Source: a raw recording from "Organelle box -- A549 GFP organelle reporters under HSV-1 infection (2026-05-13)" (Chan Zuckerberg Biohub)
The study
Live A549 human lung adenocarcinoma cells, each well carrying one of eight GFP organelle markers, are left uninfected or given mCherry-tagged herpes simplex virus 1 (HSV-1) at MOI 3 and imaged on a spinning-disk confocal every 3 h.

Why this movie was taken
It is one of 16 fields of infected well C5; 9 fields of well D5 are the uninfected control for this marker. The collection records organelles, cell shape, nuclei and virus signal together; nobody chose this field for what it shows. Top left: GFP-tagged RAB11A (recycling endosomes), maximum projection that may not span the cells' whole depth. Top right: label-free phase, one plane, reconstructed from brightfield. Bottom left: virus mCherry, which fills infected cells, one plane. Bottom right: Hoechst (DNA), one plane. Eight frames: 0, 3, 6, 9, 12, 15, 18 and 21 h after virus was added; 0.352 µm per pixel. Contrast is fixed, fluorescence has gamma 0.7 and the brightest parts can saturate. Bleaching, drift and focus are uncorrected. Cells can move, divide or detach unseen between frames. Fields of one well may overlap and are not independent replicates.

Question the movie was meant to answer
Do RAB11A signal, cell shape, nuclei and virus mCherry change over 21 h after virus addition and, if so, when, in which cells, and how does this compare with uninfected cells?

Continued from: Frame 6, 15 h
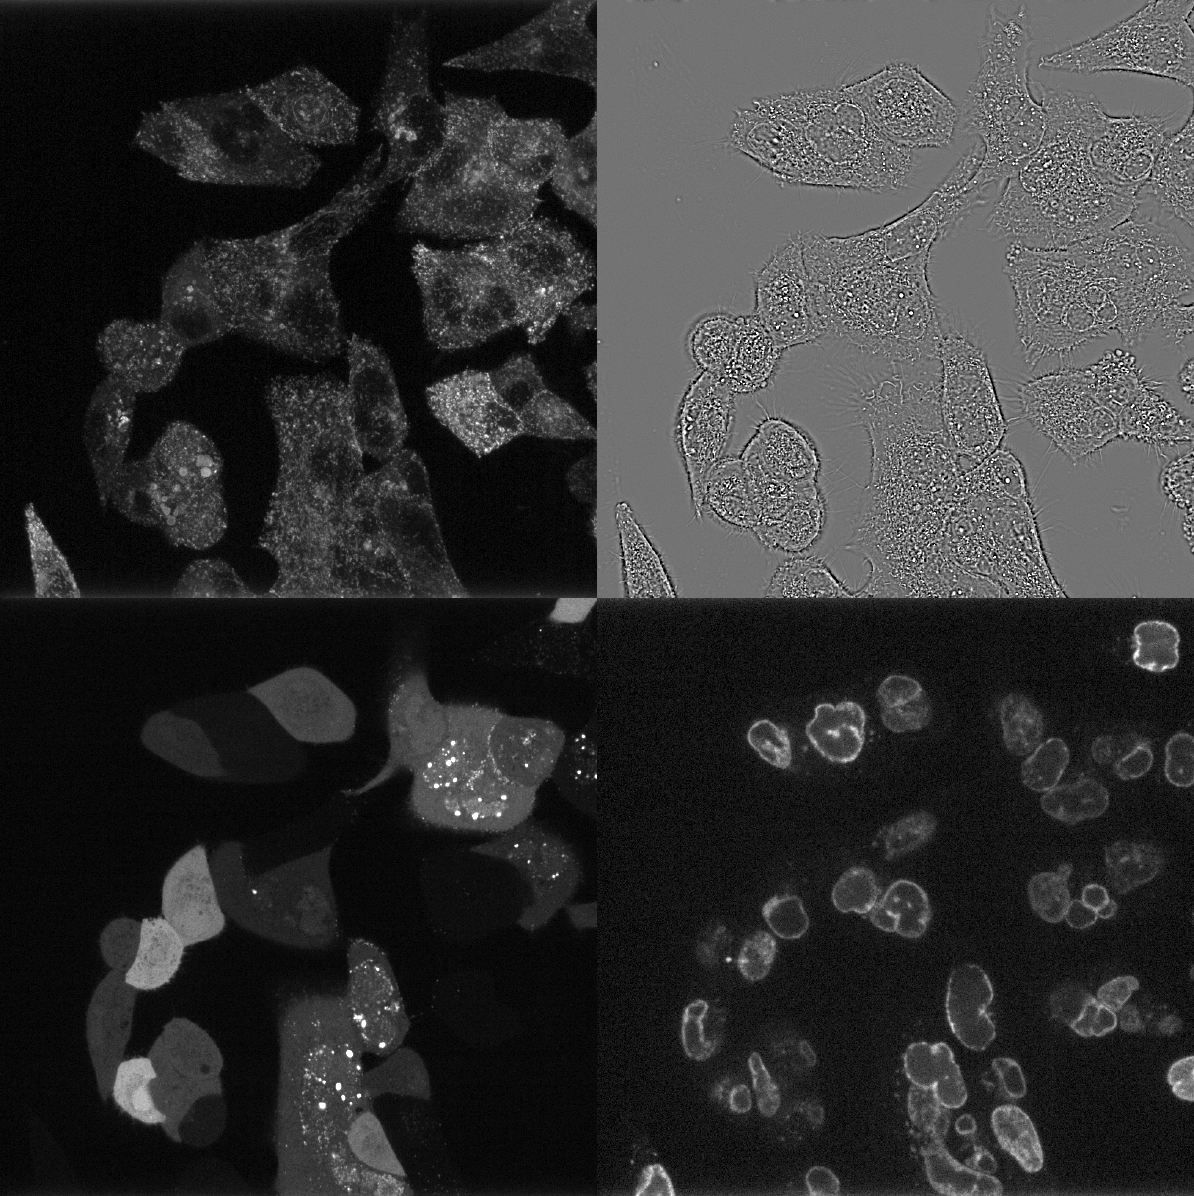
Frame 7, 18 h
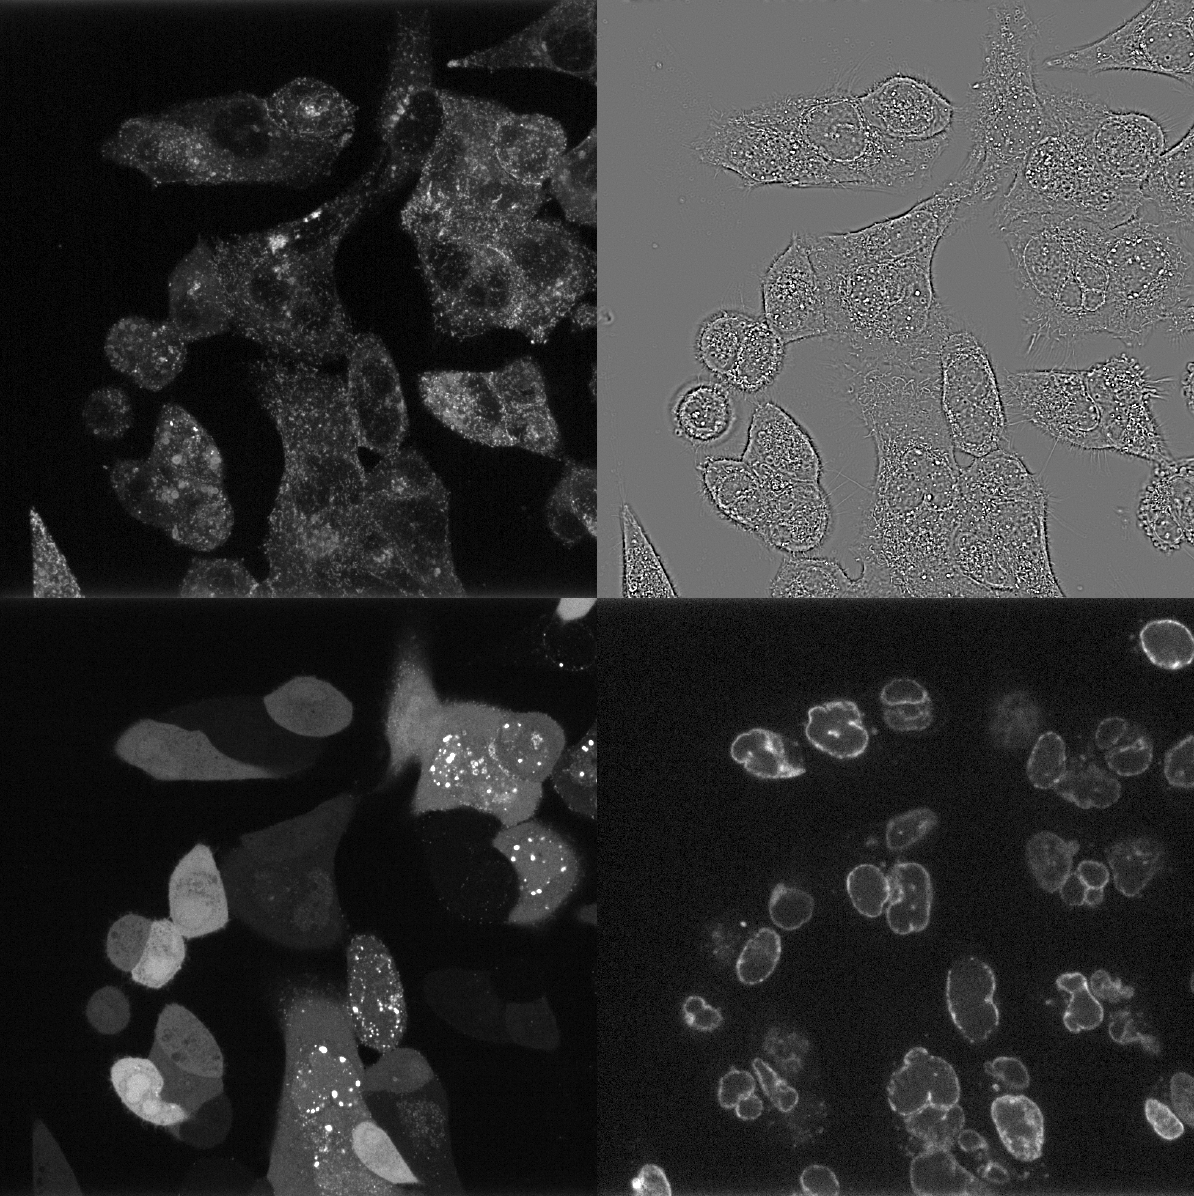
Infection is still recruiting cells into viral expression, while some advanced ones lose adhesion. mCherry has strengthened in the upper group's left cell, the bridging cell and a puncta-bearing right-hand-island cell, whose cytoplasm now fills with reporter. The RAB11A-rich right-hand-island cell and its lower neighbour have risen to faint but clear signal.

The elongated left-edge cell has rounded into an isolated sphere with a smaller, lobed nucleus, probably by losing substrate adhesion. It retains diffuse mCherry, arguing against lysis, but its bright RAB11A cluster is gone.

RAB11A has instead gathered into a bright cluster in a central-island cell whose mCherry has just become obvious, and over the nucleus of the upper group's first responder, while the bridging cell's compact spot has loosened. In these cells coalescence looks asynchronous and sometimes transient. In infected fibroblasts, early endosomes likewise gather beside the nucleus around the onset of late gene expression and later spread out again (PMC7948757), although here movement and shape changes contribute.

The central island's paired nuclei show clearer interiors within chromatin rims, and typical nuclear profiles have grown from about 180 to 240 µm² since 12 h while uninfected ones have not. Replication compartments probably continue to expand; in Vero cells, nuclear volume had also risen by 12 h (PMC6832731).

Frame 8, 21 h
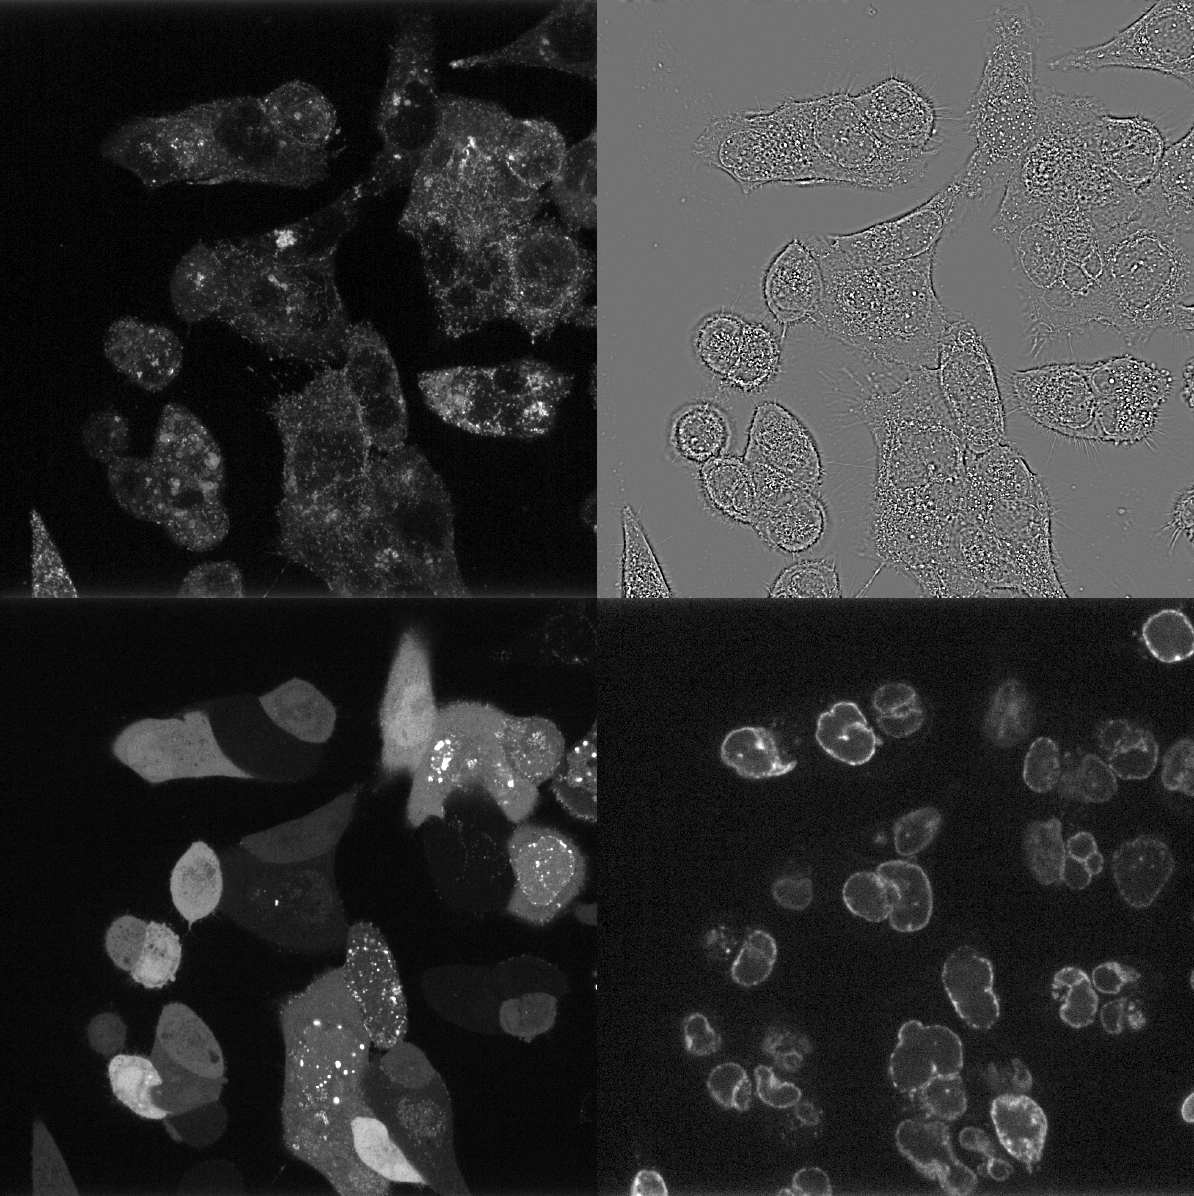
Recycling endosomes are collapsing into coarse bodies in the contracted right-hand group, which contains the RAB11A-rich cell and two neighbours. The group has drawn into a compact body with a knobbly free margin, and its nuclei have become more broken-looking rims. The largest RAB11A bodies overlie the lower neighbour, whose mCherry has more than tripled since 18 h; the RAB11A-rich cell has coarsened too but stays faint. Uninfected fields show no such coarsening over 21 h, so advanced infection is the likely driver, though dying cells could contribute. The central island's RAB11A cluster has persisted and compacted, so my 18 h view of coalescence as transient does not hold for every cell.

Adhesion keeps failing: the bright left-edge cell has rounded to a lemon shape with a thin tail, and the island's basal cell has pulled in, leaving retraction fibres. The bridging cell has brightened by about half, but early responders remain near plateau.

In one right-hand-island cell, mCherry puncta now outline the nucleus, and RAB11A puncta follow the same contour, suggesting perinuclear accumulation of both. Its neighbour and the upper group's middle cell remain nearly dark, so expression is still uneven at 21 h. Uninfected wells instead fill their gaps, lack mCherry and keep evenly stained nuclei, which ties the contraction, chromatin rims and RAB11A coarsening to infection at the level of the population.

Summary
HSV-1 expresses and replicates its genome in the nucleus; mCherry reports that expression, while RAB11A-positive recycling endosomes return membrane to the surface. At 0–3 h the A549 cells carried scattered RAB11A puncta and juxtanuclear patches, without detectable mCherry, though edge cells began retracting by 3 h. By 6 h one upper-group cell and, barely, a few central-island cells were positive, and many more had contracted. From 9 h mCherry rose sharply in some cells and unevenly in others; the upper group's first responder levelled off from 9 h and most left-edge ones by 15–18 h, while late ones were still brightening at 21 h. Chromatin formed rims around dark interiors, clear by 9 h and sharp by 12 h, and nuclear profiles later enlarged, consistent with viral replication compartments displacing chromatin. The islands split, and several positive left-edge cells rounded, although others stayed or became spread. RAB11A first became finer and more dispersed in some cells, then gathered into coarse bodies or clusters from 12 h, most strikingly in the contracted right-hand group at 21 h. Retained diffuse mCherry argues against widespread lysis.

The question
Largely answered for the population, less so for single cells. All four features changed, and uninfected fields did not follow. mCherry was absent at 0–3 h, faint at 6 h, obvious by 9–12 h and detectable in almost every cell at 21 h, with large differences in brightness; two uninfected fields stayed dark. Cell cover fell from 67% to 42% here, with contraction evident by 6 h, before most cells had detectable reporter, whereas uninfected fields filled to 97–98%. Strongly rimmed nuclei rose from 6% or fewer through 6 h to about 28% at 9 h and 48% at 18–21 h, against 2–7% in uninfected fields at 18–21 h. RAB11A coarseness roughly doubled, beginning locally at 12 h, and fell slightly in uninfected fields; it was neither universal nor proportional to mCherry. Overall RAB11A brightness fell in both, so that dimming is not evidence of infection. A second infected field of the same well showed the same pattern, but one well of each condition is not independent replication. Rounding stacks RAB11A in the projection, and single planes complicate mCherry and Hoechst comparisons.

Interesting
1. The upper group's middle cell stayed nearly mCherry-dark through 21 h, at about one sixth of its right neighbour and one twelfth of its left, despite a sharply rimmed nucleus. Reporter expression may lag behind or underreport infection. Confidence is moderate; stain for ICP4 and ICP8 after imaging, with uninfected controls.

2. Reporter distribution differs: some cells fill evenly, whereas others hold bright inclusions that persist for hours, and by 21 h one right-hand-island cell has mCherry and RAB11A puncta outlining its nucleus. Lysosomal capture, reporter aggregation or different infection states could explain this. The pattern is clear, its cause uncertain; test with LAMP1, capsid staining and an untagged-mCherry control.

3. RAB11A reorganisation does not track reporter brightness. It coarsens in a faint RAB11A-rich cell and most strongly over its moderately bright neighbour, and clusters in a central-island cell between 15 and 18 h, just as its mCherry becomes obvious, while several brighter cells keep finer puncta. Infection stage may matter more than reporter amount: in infected fibroblasts early endosomes gather beside the nucleus and later disperse (PMC7948757), and HSV-1 envelopment uses recycling membranes and needs Rab11 (PMC8262985). Stalled recycling or stress are alternatives. Confidence in the mismatch is moderate and in its cause low; test with transferrin-recycling assays, glycoprotein co-staining and correlative electron microscopy.

